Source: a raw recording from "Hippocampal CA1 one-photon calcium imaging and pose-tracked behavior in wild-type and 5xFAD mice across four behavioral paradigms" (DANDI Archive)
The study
The archive holds 201 sessions from 47 mice in open fields or contextual fear learning, some given saline or the NMDA-receptor blocker MK-801. It was collected for asking how CA1 cells represent place, movement, objects and context across days, genotypes and treatments.

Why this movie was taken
It is one recording of many, not chosen for its content. Wild-type male F38, 11 months old, explores a round 98 cm arena on day 1 of 3; its drug group is MK-801, but nothing was injected that day. Dorsal CA1 is filmed through a GRIN lens; GCaMP6s brightens as calcium rises. Left: fluorescence, fixed contrast. Right: local dF/F above each pixel's 30th percentile, diffuse background removed, black 0 to white +28.2%; field-wide changes show only on the left. Pixels 2.47 µm. Clip 0-59.43 s, starting 381 s into the session; 178 frames, each averaging 10 (about 0.34 s), so fast events blur. Motion-corrected by the authors, lossy compression, no bleaching correction stated. Auto-scored rearing: 6.9-8.8, 9.8-10.7, 41.5-42.5, 57.1-58.9 s. Centre zone 11.9-13.2 s; by the wall 16.9-53.7 s and in shorter bouts. Two-second mean speed ranges from 1 to 25 cm/s. The animal is not shown.

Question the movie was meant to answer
Which places in the CA1 field change in calcium signal, when, and does this relate to speed, rearing or arena zone?

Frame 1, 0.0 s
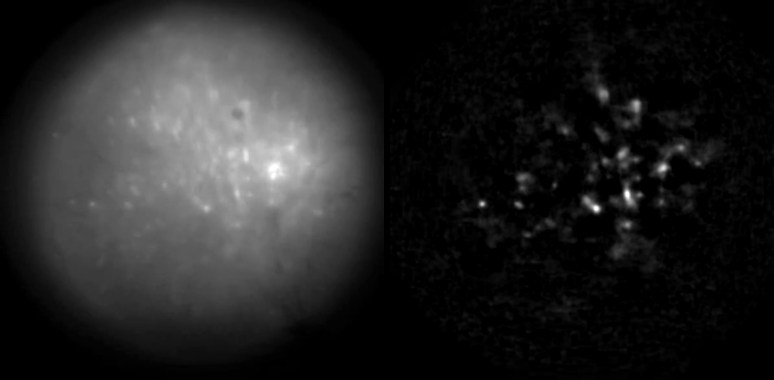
Dorsal CA1 pyramidal cells, seen from above through the GRIN lens, are the main candidates for the bright points here, although the CAG promoter does not confine GCaMP6s to them and some points could be interneurons. When such a cell fires a burst, voltage-gated channels and NMDA receptors let calcium in, GCaMP6s binds it and brightens, and the signal fades over a second or more as calcium is pumped out and the indicator unbinds. In other work, many of these cells fire in particular places, with rate also shaped by speed and theta state, while local interneurons keep most cells quiet; neighbours in the tissue need not share a place field. This recording asks whether such activity follows running, rearing or wall and centre in an undrugged wild-type mouse.

The network is already sparsely active: a few dozen cell-sized spots sit above their own baseline, scattered across the central field with dark tissue between them. The brightest point in raw fluorescence is also the third strongest in dF/F, so calcium contributes to it, but its cluster is bright well beyond that one active spot, so expression or focus probably contributes too. Fainter, blurred patches are probably out-of-focus cells or neuropil, which one-photon imaging cannot separate. Some signals may be decaying from firing before the clip, and one frame cannot tie any to behaviour.

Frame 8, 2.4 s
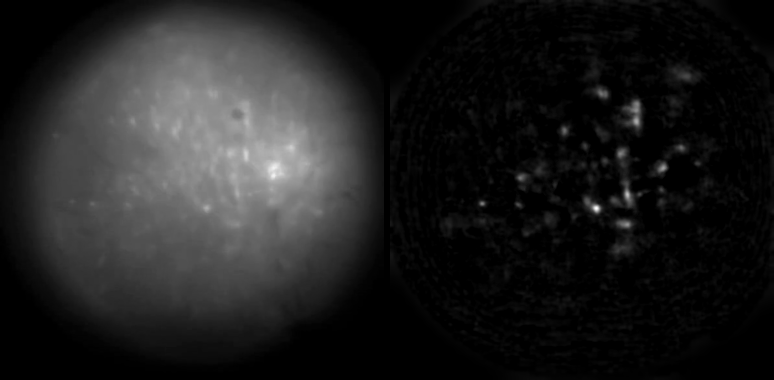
CA1 loses fluorescence as a whole while the mouse sits almost still by the wall (1-2 cm/s). Raw signal falls about 9% across the field in 2.4 s, probably as neuropil and out-of-focus cells quieten; blood volume, focus or light level could contribute, and dF/F is built to remove this shared fall.

On top of it, a few cells change their calcium separately. The brightest cell in the central column and the isolated cell far to its side lose about a third of their dF/F over two seconds, as expected if firing has stopped or slowed and calcium is being cleared. The cell just below that column instead peaks near 1.0 s and eases back, while a second spot beside an already active cell near the top strengthens by 2.0 s. These opposite changes in nearby cells cannot come from the shared dimming and probably reflect separate inputs to each cell.

Much of the remaining set holds its signal. Those cells may keep firing, but slow GCaMP6s decay could also keep them above baseline this early in the clip. A broad, faint patch near the upper edge is more likely out-of-focus cells or neuropil than one soma. No scored rearing or centre entry falls here.

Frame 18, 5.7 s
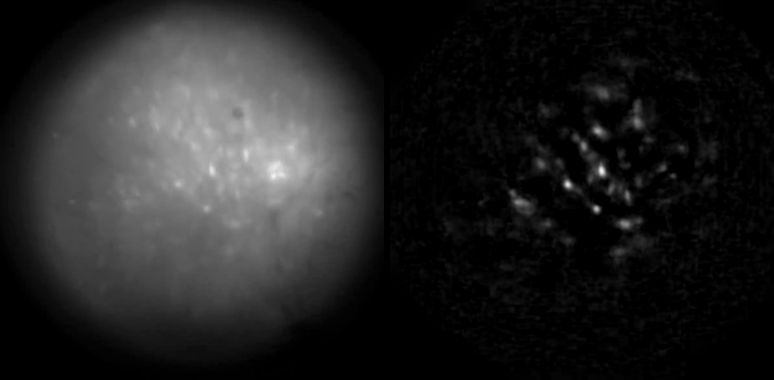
CA1 turns its active set over just as the mouse goes from near rest to running (2 cm/s over 2-4 s, 16 cm/s over 4-6 s). Raw fluorescence across the whole field reaches its low at 3.0 s and then climbs about 12% by 5.7 s, so a diffuse, field-wide signal follows the change of state.

Cells that were quiet switch on one after another. A cell beside the central column brightens by 3.0 s. Its neighbour rises sharply between 3.4 and 4.0 s, becomes the brightest in dF/F and is still strong at 5.7 s. A third, above them, follows by 4.7 s, and another, to the side, climbs from 5.0 to 5.7 s. Such fast onsets fit bursts of spikes loading the soma with calcium. The column cells and the isolated lateral cell decline more gradually, as clearance would predict, so their earlier signal was not a fixed offset.

Run onset may have recruited these cells, but the mouse also leaves the wall zone at 4.7 s, so successive place fields could stagger them in the same way; the first cell is up before the fast bin begins. The haze around the brightest cell and the broad lateral patch probably include neuropil or out-of-focus cells. All these onsets precede the first scored rear at 6.9 s.

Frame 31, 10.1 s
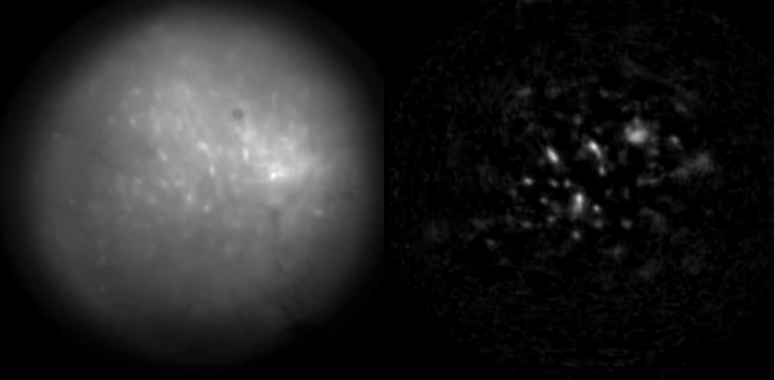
CA1 replaces one active group with another, and its compact and diffuse signals part company. The side cell that was rising at 5.7 s peaks around 6.4 s, when a spot beside it also strengthens; both then fade with most of the earlier set. The strongest cell of that set loses half its rise in about four seconds, which gauges how slowly these signals clear here. By 8.4-8.7 s the remaining cell signals are the weakest so far, yet raw fluorescence across the field stays high after the fastest run so far (25 cm/s over 6-8 s). Fast running therefore raises the diffuse signal without holding this set of cells on.

A cell just above the former brightest one begins to rise at 8.7 s and is strong by 9.4 s. By 10.1 s it is joined by a cell to its side, an elongated source below that may be two overlapping cells, and a broad source nearer the top that is probably out of focus or several cells.

The quiet spell overlaps the first scored rear (6.9-8.8 s), but some cells were already dimming before it, and that bout overlaps the fast run, so rearing and running are mixed in it. The first new onset comes as that rear ends, while the later ones appear around the start of the second (9.8 s). With opposite trends in the two rears, a simple rearing response is not supported; position could contribute. The haze beside the brightest raw cluster may be neuropil or a focus shift.

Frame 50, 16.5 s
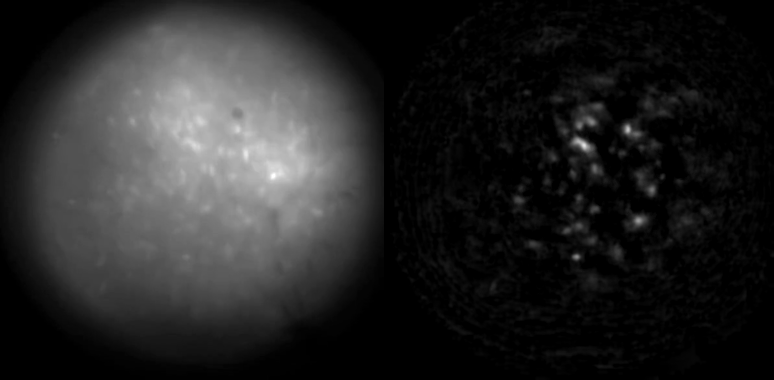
CA1 keeps handing activity from cell to cell as the mouse passes through the centre zone. The elongated source peaks near 10.7-11.1 s, when it looks two-lobed and so more like two overlapping cells, then decays over several seconds as calcium clears. Over 11-12 s a group above them brightens, on the site of the cell that came on at 9.4 s and beside it. The broad source near the top breaks up, leaving a compact cell dominant by 13.4 s, which supports several sources there rather than one blurred soma.

A low, isolated cell appears by 13.4 s, and a cell beside the elongated source, active since the opening, strengthens again, so both rises overlap the centre visit (11.9-13.2 s). Their later signal may be decay or continued firing. One visit cannot separate centre coding from a particular place, and speed stays moderate through it (11-14 cm/s).

After a weaker spell at 15.4 s, a cell in the upper group rises again by 16.5 s, and a broad lower source sharpens. Both changes precede the long wall bout (16.9 s), so arrival there did not trigger them; they come as the mouse speeds up from 9 to about 18 cm/s on its approach, which could contribute.

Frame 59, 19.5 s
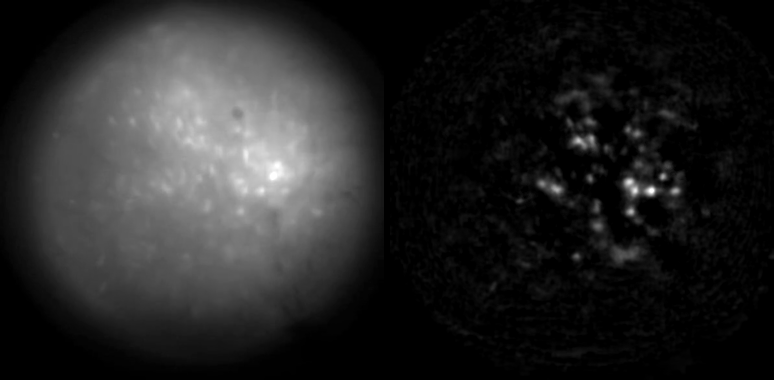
CA1 now recruits a tight group of neighbouring cells, one after another, as the mouse begins its long wall bout (16.9 s). One cell beside the brightest raw cluster is already rising at 16.8 s and stays strong. Its neighbour switches on by 18.1 s and matches or exceeds it by 18.5 s. A third appears on the other side by 18.8 s, and by 19.5 s more have joined above and below. Raw fluorescence also brightens there, so calcium probably rises in the somata and surrounding neuropil. The staggered onsets argue against one flash of scattered light; shared input is possible, but overlapping place fields could also cluster by chance.

Elsewhere, the lower source that sharpened at 16.5 s fades, a lateral cell rises and decays, and a nearby pair strengthens between 18.8 and 19.5 s. The upper group persists, with a second cell beside the first by 18.1 s.

Most new onsets follow wall arrival by one to three seconds, so they may reflect a particular stretch of wall, heading or speed rather than the wall itself.

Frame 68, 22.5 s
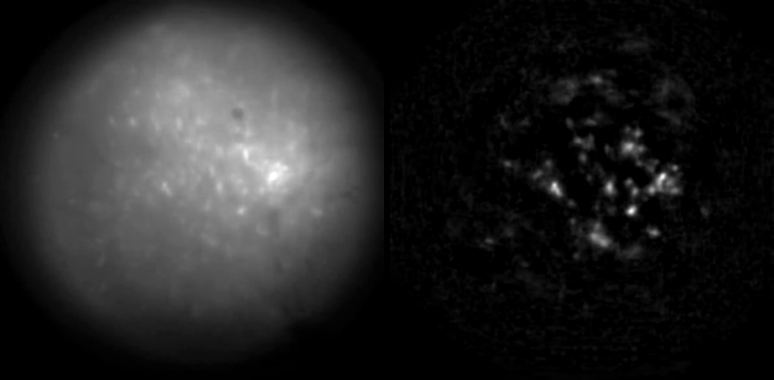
CA1 switches on several widely separated cells almost together, the densest burst of onsets so far, then shifts activity again within the tight group. Between 19.1 and 20.1 s, one of the lateral pair, the cell just below the group, a low source and a patch near the top all brighten. The lateral cell and the one below the group also stand out in raw fluorescence. Such near-synchrony could reflect a shared input or coinciding place fields; mean speed barely changes (8 then 10 cm/s), the field as a whole does not brighten and the tissue stays within a fraction of a cell diameter, so neither acceleration, a shared flash nor lateral movement is a likely cause. Averaging over 0.34 s cannot resolve spike order or a ripple-like event.

The lateral cell then declines slowly, as clearance with little further firing would predict, while the cell below the group stays strong for about a second and a half before easing. The group's first-recruited cells fade, a far-side source that joined at 19.5-19.8 s rises a second time at 21.5-21.8 s, and a previously quiet cell on the near side comes on by 22.2-22.5 s.

The mouse stays by the wall without a scored rear, so neither zone nor rearing explains this turnover; position along the wall might.

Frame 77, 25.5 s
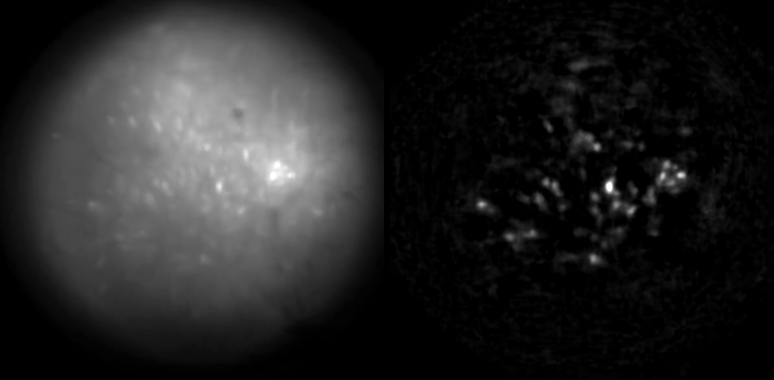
CA1 sustains a strong response in one cell while activity around it changes hands as the mouse slows (13 to 4 cm/s). The cell that came on beside the tight group at 22.2-22.5 s climbs over about two seconds to a peak near 24.2 s, stands out in raw fluorescence too, and is only about a tenth lower at 25.5 s. That long climb suggests repeated firing; the flat top in dF/F is partly clipping at display white.

The lateral cell and the cell below the group fade gradually, as clearance would predict. Within the group, signal moves from its earlier strongest source to compact outer cells by 24.5-25.5 s, and in the upper group one cell fades while its neighbour persists. Low lateral sources appear by 23.5 s and a spot below the fading lower source by 24.5 s. By 25.5 s the isolated far lateral cell that was fading in the clip's first seconds is active again, so it can be recruited twice within half a minute; the mouse was by the wall both times.

The mouse remains by the wall without rearing, so zone alone does not explain this turnover; changing position or slowing might.

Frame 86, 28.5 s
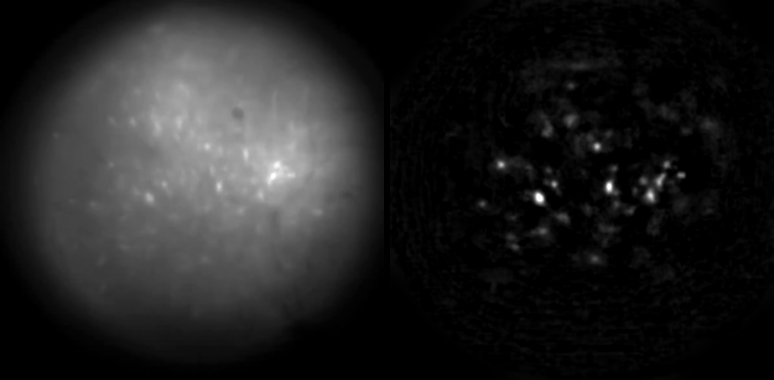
CA1 switches on two separate cells on the lateral side almost together while the mouse is nearly still (2 cm/s), and activity within the tight group shifts again. Between 27.5 and 28.2 s, a weakly raised lateral cell jumps to among the brightest in dF/F and becomes plain in raw fluorescence, and an isolated cell above it also appears. These abrupt rises fit bursts of firing. Raw fluorescence across the field falls about 7% between 26.2 and 28.2 s, so the cells brighten against a dimming background, and faster running cannot have recruited them. Firing at rest could be place-related, since place cells elsewhere keep coding location during immobility [PMC13400744], or part of a brief population burst; no field potential was recorded to tell.

In the tight group, an inner elongated source regains strength by 26.2-26.5 s. A cell at its lower edge then climbs to a peak near 27.5 s, while the compact outer cells weaken. The far lateral cell and low sources fade, as clearance would predict.

The central cell is still bright but has lost about a third of its rise since 24.2 s, slower than the three to four and a half seconds in which several other cells lost half, so some further firing is possible but not required. The mouse is still at the wall without a scored rear, so zone and rearing again do not explain the new onsets.

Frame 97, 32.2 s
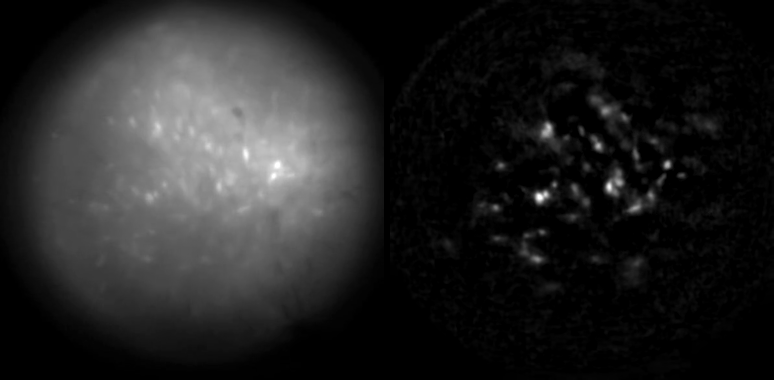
CA1 adds cells in two waves, the first while the mouse is almost still (2 cm/s), the second as it moves off (8 cm/s over 30-32 s). An elongated source below the tight group emerges by 29.2 s, peaks around 30.2-30.9 s and then fades, as expected from a burst followed by calcium clearance. It overlaps the site of the cell below the group that was active from 20 s, so it may be that cell plus a neighbour. A cell in the upper field switches on by 29.9 s and persists, while another above the central cell strengthens to 30.2 s and then eases. The lateral cell keeps most of its signal, so it may still be firing, but the central cell is down to about half its peak, closer to slow clearance than to sustained firing.

By 31.6-32.2 s, new signal appears beside the lateral and central cells, in a patchy band near the top and in low lateral sources. Raw fluorescence across the field also turns upward, from a low near 30.2 s, as the mouse speeds up. Run onset or shared input could recruit such scattered cells. However, the raw bright cluster and vessel shadows also change sharpness, so a focus shift may contribute, and these late sources are less secure evidence of firing.

The mouse remains by the wall without a scored rear, so neither explains either wave.

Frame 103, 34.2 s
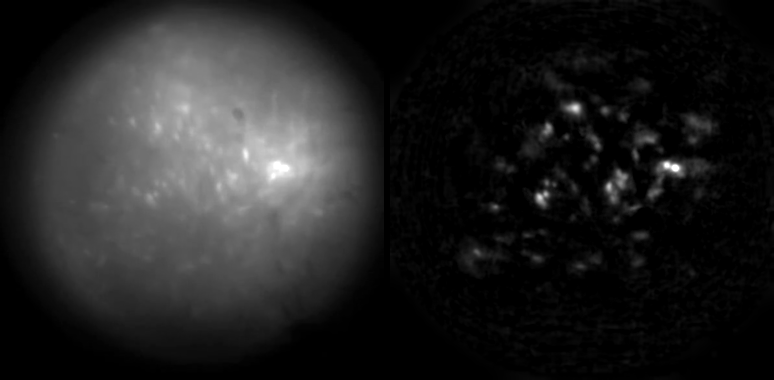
CA1 now recruits two adjacent cells in the brightest raw cluster, one after the other. The first is already raised at 32.2 s and strengthens by 32.9 s. Its neighbour, barely visible at first, climbs steadily to match it around 33.6 s and overtakes it by 33.9 s. Raw fluorescence also brightens there, consistent with calcium rising in both cells. Their different time courses argue against a purely shared focus change, although the haze beside them may be neuropil or scattered light. Farther up, a quiet cell appears at 33.9 s and is strong by 34.2 s, as a burst of firing would predict.

The long-active lateral cell slowly dims, and signal in the central pair shifts from its lower toward its upper part. The band near the top and the low sources that appeared around 32 s fade, so they were transient, whether from firing or movement. Broad patches growing at the sides are probably out of focus.

The mouse remains by the wall without a scored rear, so neither explains these staggered onsets; position or speed might.

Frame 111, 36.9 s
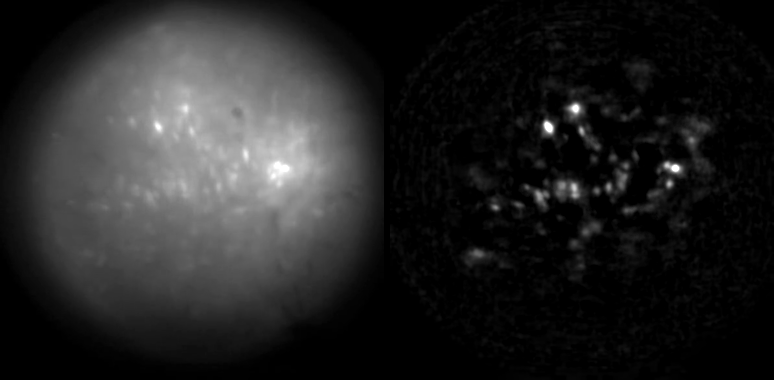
CA1 strongly re-recruits an upper cell while its neighbour, which switched on at about 34 s, keeps responding. That neighbour strengthens to about 35.6 s and is brightest near 36.3 s, so repeated firing is likely. The re-recruited cell is the one that came on at 29.9 s and had been fading; it sits at 35.9 s at a little over half its earlier dF/F, then jumps by 36.6 s to among the brightest and stands out in raw fluorescence too, as a second, larger burst loading the soma with calcium would predict.

Between the lateral and central cells, a faint source present by 35.6 s grows into a row of several by 36.6 s, probably several neighbouring cells.

The whole field also changes state: raw fluorescence falls to a low at 35.3 s, steps up about 5% in one averaged frame and is about 10% higher by 36.9 s, as the mouse goes from 4 to 8 cm/s. The rise is about 15% far laterally but only a few per cent beside the bright cluster, so it is not one uniform change in light. Because raw points also sharpen, a focus shift may contribute to it and to the row, more than to the much larger upper jump.

In the bright cluster, the first-recruited cell fades while its partner persists, supporting separate firing. The lateral and central cells weaken, as clearance would predict. The mouse is still by the wall without a scored rear, so neither explains the onsets.

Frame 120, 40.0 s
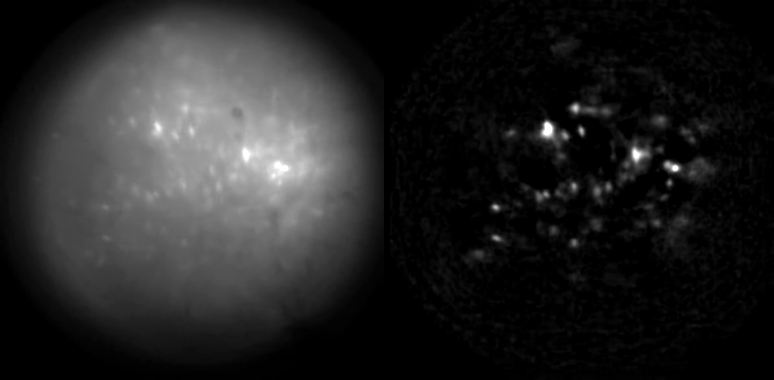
CA1 switches on a new cell between the upper field and the brightest raw cluster, while the two recently recruited upper cells diverge. The new cell is only faint at 38.3 s, clear by 38.9 s and among the strongest by 40.0 s. It also brightens in raw fluorescence, as repeated firing would predict, with surrounding haze that may be neuropil or scattered light. The uppermost cell fades as its calcium clears. The cell below it holds its signal and broadens by 39.6-40.0 s, so it probably keeps firing, perhaps with an overlapping neighbour.

A streak beside the uppermost cell is clear by 38.9 s; it could be a process or a row of somata. A low cell peaks around 37.6-37.9 s, then fades, and two lateral cells strengthen by 38.9 s. The thin line near the low cell at 37.6 s may be a vessel edge shifting with tissue movement.

The main onset precedes the next scored rear (41.5 s) by over two seconds, with the mouse still by the wall, so neither rearing itself nor wall arrival explains it.

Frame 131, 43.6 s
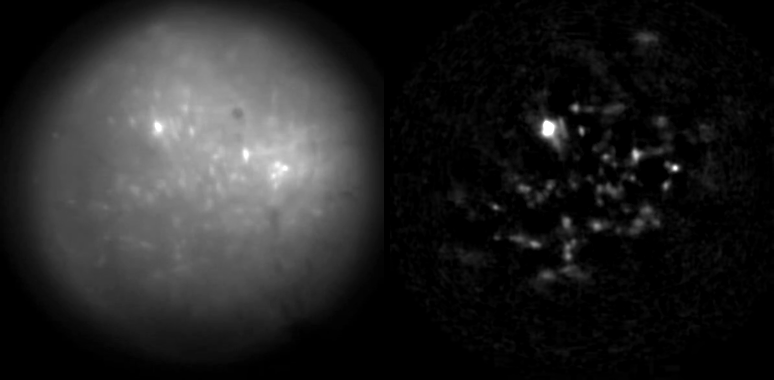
CA1 raises calcium in a band of low sources during and just after a rear (41.5-42.5 s), while one upper cell fires again. Diffuse low signal appears by 41.6 s, around rear onset, but its compact points come on in turn: the low column by 42.3 s, a spot in the lateral streak by 43.0 s and one above the column by 43.3 s, the last two after the rear has ended and as the mouse slows (12 to 4 cm/s). That stagger argues for separate recruitment of some of them, although a blurred patch sharpening into points also fits tissue shifting in focus with posture. Since most follow or outlast the rear, they are weak evidence for rearing cells.

The upper cell eases slightly through the rear, then strengthens sharply between 43.0 and 43.6 s in raw fluorescence, so renewed firing is likely; clipping makes it look steady in dF/F. The streaks beside it could be its dendrites, neighbouring processes or movement. The cell that switched on at about 39 s declines from 41.3 s, as clearance would predict, and a thin line appears beside it. In the bright cluster, the long-active cell persists while a cell below it strengthens at 42.0-42.3 s, during the rear, then eases.

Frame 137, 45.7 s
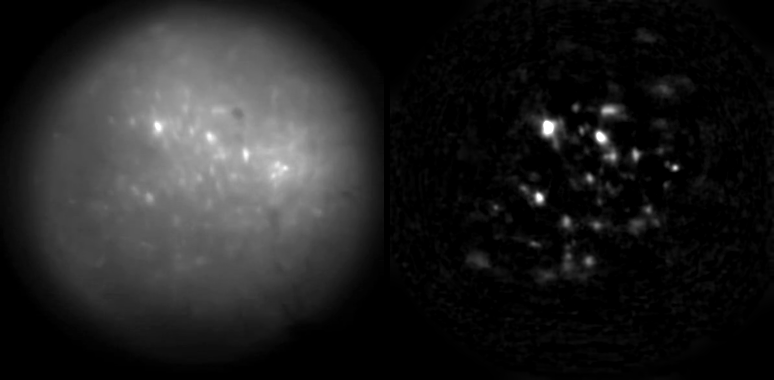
CA1 switches on two well-separated cells about a second apart as the mouse comes almost to rest (1 cm/s over 44-46 s), while the persistent upper cell stays strong. The first is the lateral cell that fired from about 28 s: it has faded to a faint spot, then jumps between 44.0 and 44.3 s and holds its signal. Both of its bursts began with the mouse by the wall and slow or nearly still, which would suit a cell tied to a resting place or state, but two events cannot establish that.

The second, between the upper cell and the one that came on at about 39 s, emerges at 45.0 s and is among the brightest in dF/F by 45.7 s. Both also stand out in raw fluorescence while the field as a whole dims, as bursts loading the somata would predict, and their separate timing argues against a shared focus shift. CA1 thus recruits strong cells without running.

Near the second cell, a neighbour strengthens by 45.0 s and the elongated source above brightens from 44.7 s, so nearby cells may share input or have overlapping fields. Most of the low streak and column weakens, through calcium clearance or tissue settling back in focus, though a separate spot beside the column grows from 45.0 s.

The new onsets come roughly two to three seconds after the rear, with the mouse still by the wall, so position or stopping remains likelier than rearing itself.

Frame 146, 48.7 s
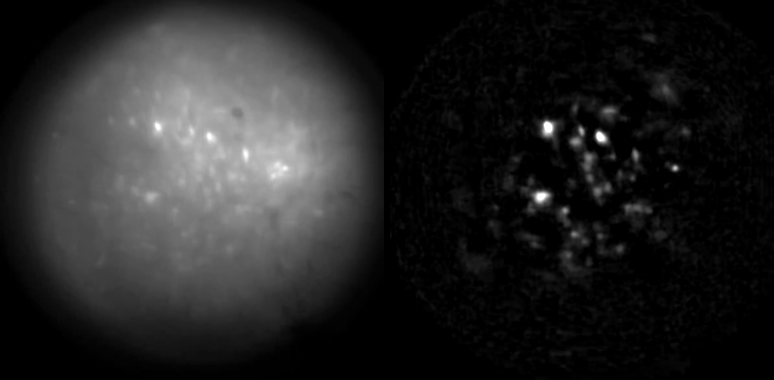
CA1 keeps three cells bright while weaker sources around them turn over and the mouse moves off again (1, then 13, then 23 cm/s). The persistent upper cell, the second upper cell and the reactivated lateral cell all stay bright. The upper cell's raw signal slips by about a sixth in three seconds, and the second upper cell falls by a similar share from its 46 s peak, slower than cells that lost half in three to four and a half seconds, so some continued firing is likely. The elongated source above and the neighbour that strengthened near 45 s fade, as calcium clearance would predict. Raw fluorescence across the field climbs about 7% between 46 and 48.4 s as running resumes.

Between the two upper cells, a faint spot at 47.0 s is clear by 47.7 s, and a second joins beside it by 48.3 s; their staggered rises suggest separate firing. A patchy column below them then fills in by 48.7 s, perhaps several cells or neuropil.

The lateral cell broadens to one side from 48.3 s as a source next to it rises. A source appeared at that same place beside it near 32 s, so a real neighbour is likelier than blur alone. Many low sources become diffuse from 47.0 s, so a local focus shift may still contribute to the column.

The mouse is still by the wall without a scored rear, so neither explains the new onsets.

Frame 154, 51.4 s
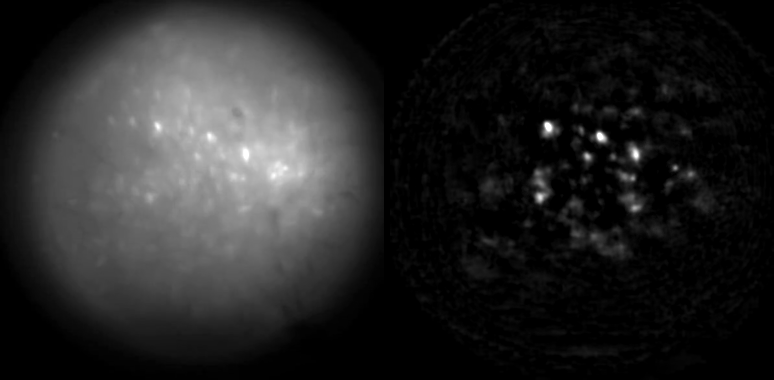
CA1 reactivates the cell that switched on at about 39 s, between the upper field and the brightest raw cluster, during the fastest stretch of the wall bout (23 cm/s over 48-52 s). That cell is only weakly raised at 49.0 s, then climbs from 49.7 s to a peak by 51.0 s. Its raw fluorescence also rises, so a new round of firing is likely. A return to its place field could explain this, but so could speed or shared input; the mouse was also running, more slowly (13 cm/s), at its first burst.

The two upper cells still look saturated in dF/F, but their raw signals fall smoothly through this interval by about a tenth to a sixth, with no new rise, so little fresh firing is needed to explain them.

Below the reactivated cell, a broad source strengthens by 49.7 s, peaks around 50.0-50.4 s and eases, so the recruitment is local but not identical in timing. The patchy column fades to one compact source by 50.0 s, suggesting that one cell there outlasted weaker neighbours or neuropil.

The lateral cell dims gradually as calcium clears, with a patch appearing above it by 51.0-51.4 s. Low sources also become diffuse, so a focus shift may contribute there. Raw fluorescence across the field is near its highest. The mouse remains by the wall without a scored rear, so neither explains the reactivation.

